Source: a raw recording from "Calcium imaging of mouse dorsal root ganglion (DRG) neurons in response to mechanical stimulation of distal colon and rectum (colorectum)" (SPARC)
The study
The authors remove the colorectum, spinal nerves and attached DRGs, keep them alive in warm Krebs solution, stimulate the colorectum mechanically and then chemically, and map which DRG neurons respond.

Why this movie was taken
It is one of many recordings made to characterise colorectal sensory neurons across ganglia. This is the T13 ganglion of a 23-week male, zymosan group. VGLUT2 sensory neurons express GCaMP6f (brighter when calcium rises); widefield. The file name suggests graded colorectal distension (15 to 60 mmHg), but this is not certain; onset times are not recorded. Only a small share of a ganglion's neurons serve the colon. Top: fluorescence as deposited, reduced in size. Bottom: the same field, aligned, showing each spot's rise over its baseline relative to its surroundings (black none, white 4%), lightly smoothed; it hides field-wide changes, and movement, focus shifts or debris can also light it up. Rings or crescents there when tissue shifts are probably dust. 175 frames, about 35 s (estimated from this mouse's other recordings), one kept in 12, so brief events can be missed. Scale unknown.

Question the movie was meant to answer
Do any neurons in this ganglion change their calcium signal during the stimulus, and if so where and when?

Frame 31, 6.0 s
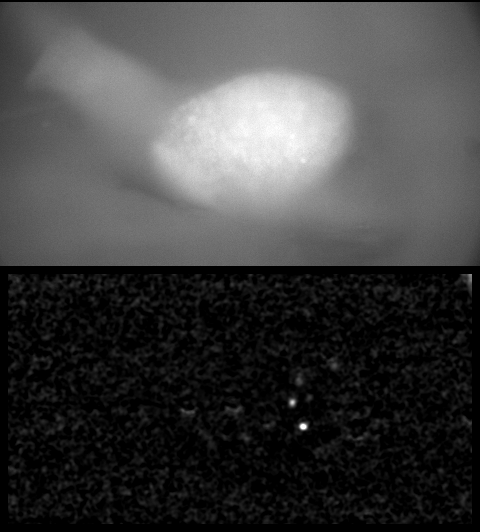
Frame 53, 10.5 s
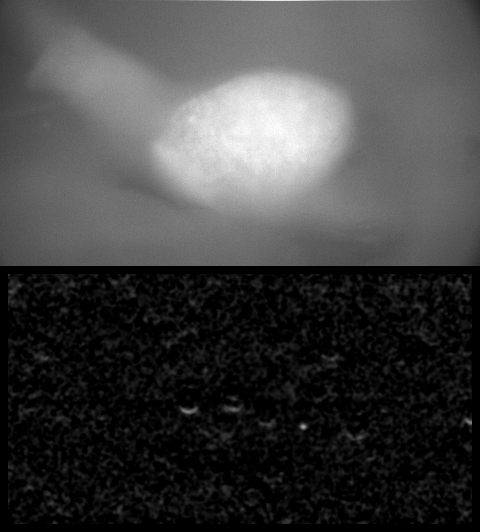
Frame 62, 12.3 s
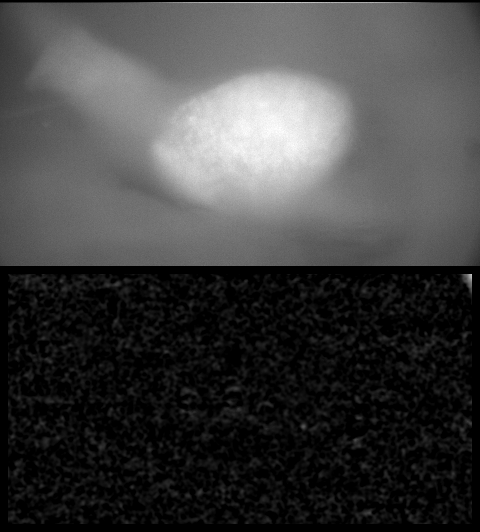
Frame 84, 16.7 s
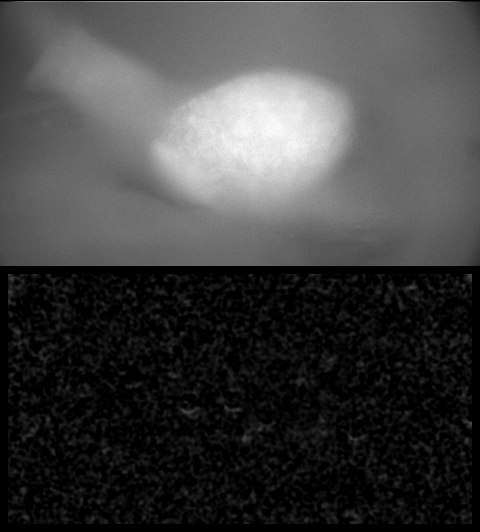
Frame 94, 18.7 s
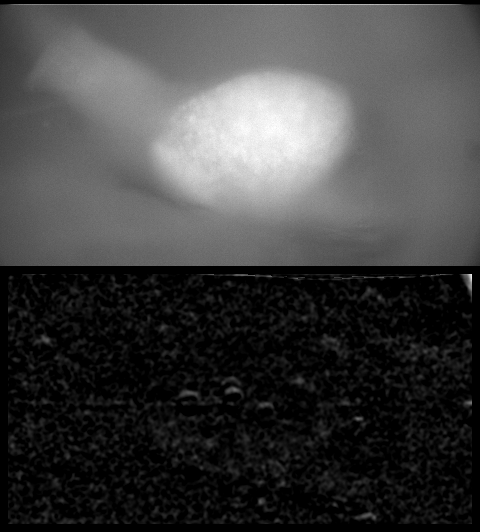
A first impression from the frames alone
Tissue displacement comes as about four growing, plateau-like excursions, a possible hidden record of the graded distension steps. Seen: the dust crescents curve one way at 0-5 s, weaken or partly invert at about 5.8-8.9 s, and return by 9.9-11.9 s. They invert at about 12.3-15.9 s, return at 16.7-17.9 s, and invert strongly at 18.7-22.9 s. They return at 23.3-23.9 s, invert most strongly at 24.9-29 s, and return by 30.2-31 s. The empty top strip is just visible in the first excursion and becomes thicker in the later ones. Onsets near 5.8, 12.3, 18.6 and 24.5 s are roughly 6 s apart, and each excursion lasts about 4-5 s. The notes treated these as unrelated tissue shifts and called the stimulus timing unknown. Inference: four growing, held excursions are what four pressure steps from 15 to 60 mmHg would produce if distending the gut tugs the nerve and ganglion. If so, the movie carries its own approximate stimulus clock. Perfusion pulses, gut contractions or handling could also move the tissue, and the first excursion is weak.

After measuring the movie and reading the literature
Ganglion is tugged in four growing, timed steps
In this movie the whole ganglion is shifted sideways four times, each time further and each time held for 4 to 5 seconds, most likely because the attached gut was being inflated in four rising pressure steps, although no pressure record was available to prove it.

No pressure log or unstimulated recording was available, so what caused the movement is inferred; the movement itself is seen.

The ganglion remains joined by its nerve to a cannulated colorectum, so filling the gut could pull on it. The first reader saw dust marks and an empty border shift about four times and asked whether this records the pressure steps.

The observation holds for 4 of 4 excursions. The frames had been aligned to the tissue before deposit, so fixed dust and the border carry the original motion, and they agree. Half-height frames are 31-51, 62-84, 93-116 and 125-148; plateaus are 2.4, 3.4, 6.2 and 10.0 pixels over noise of 0.17. Removing the alignment residual leaves the ordered staircase in y, but x is not a clean staircase. Thinning to one frame in 12 hides brief events but cannot create plateaus of some 20 frames.

It repeats, with a limit. Counting this one, 3 of 4 distension recordings show four ordered steps: two of this ganglion with nearly the same timing, and a T12 ganglion from another mouse, in x but not y. An S1 ganglion from a third mouse shows only three growing steps. Neither of 2 shear recordings of this ganglion shows an ordered staircase. They oscillate, and one has a sustained offset of up to about one pixel; after smoothing, the flexible four-pulse fit reaches 0.74-0.76 in them, so goodness of fit alone is not decisive. Order, size and return to rest are.

Distension tugging the nerve is the best explanation, about 93%. The source gives 15, 30, 45 and 60 mmHg in 5-s steps from program-controlled valves. Displacement grows faster than nominal pressure, so it marks timing and order, not pressure.

For the source this is ordinary. PMC7991386, the nearest paper opened, calls such movement unavoidable, reports up to 50 microns at 60 mmHg, and plots the shifts for a typical distension protocol in Fig 3C. I could not view that figure. In the passages read, the trace is used only for correction.

What is left is practical: approximate step times for this file. By them, 4 of the 6 most active cells here were raised before the first detectable tug, and 2 became active around step 3; in the sister recording 3 of 4 checked cells were raised early. These cells were chosen after the fact, and why they were active early is untested. They should not be read as responses to the first step without a pressure log.

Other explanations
1) Spontaneous gut contractions: not directly tested (no unstimulated movie). Hard to reconcile with ordered sizes, 31-33-frame spacing and near-identical timing in two recordings. About 3%.
2) Perfusion or pump pulses: flow in the 2 shear recordings gives oscillation with a small offset, not ordered steps. About 2%.
3) Handling, stage or camera motion, refocusing: unlikely to repeat in ordered form in 3 of 4 recordings, two mice. About 1%.
4) Registration artefact: unlikely as main cause; ganglion texture stays registered while dust and border move, and in S1, whose border and dust stay within about half a pixel to a pixel, steps appear in the ganglion itself. About 1%.
5) Distension with other pressures or step order: not excluded (the abstract of PMC6513768 prints 40 rather than 45 mmHg). About 8%, within the distension share.

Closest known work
Nearest: PMC7991386 (opened). Same: laboratory, preparation, 5-s steps, ganglion translation attributed to distension and plotted (Fig 3C). Left over here: step sizes and times for this file, the comparison with shear, and the use as a clock. 
PMC6513768 (opened): same laboratory; 15, 30, 45, 60 mmHg for 5 s each; says ganglion movement must stay below a few microns; no displacement trace in the passages read. 
PMC6625980 and PMC12140901 (not opened, abstracts): DRG imaging stability and vessel movement in the DRG; not visceral distension.

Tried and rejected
Strip width alone resolves only positive whole-pixel shifts; replaced by dust tracking. In S1 strips and dust were flat, which looked negative until the ganglion was tracked; that file was apparently not aligned before deposit. In T12 one speck tracked poorly (cc 0.25) and was dropped; the other two agree in x (r = 0.96). Dust alone gave a weak first T12 step (0.26 px); ganglion minus dust gives 0.78 px, so my earlier statement that it was near noise is corrected. Four-pulse R2 alone was dropped as the discriminator. Sharpness falls with steps (2.1 before, 1.57 in step 4) but also drifts between them, so no axial shift is claimed. Weak spots following displacement (r up to 0.96) are read as probable dust artefacts. A check failed on a script error. All five movie openings were used, so no shear control from the T12 or S1 mice was opened (none is listed).

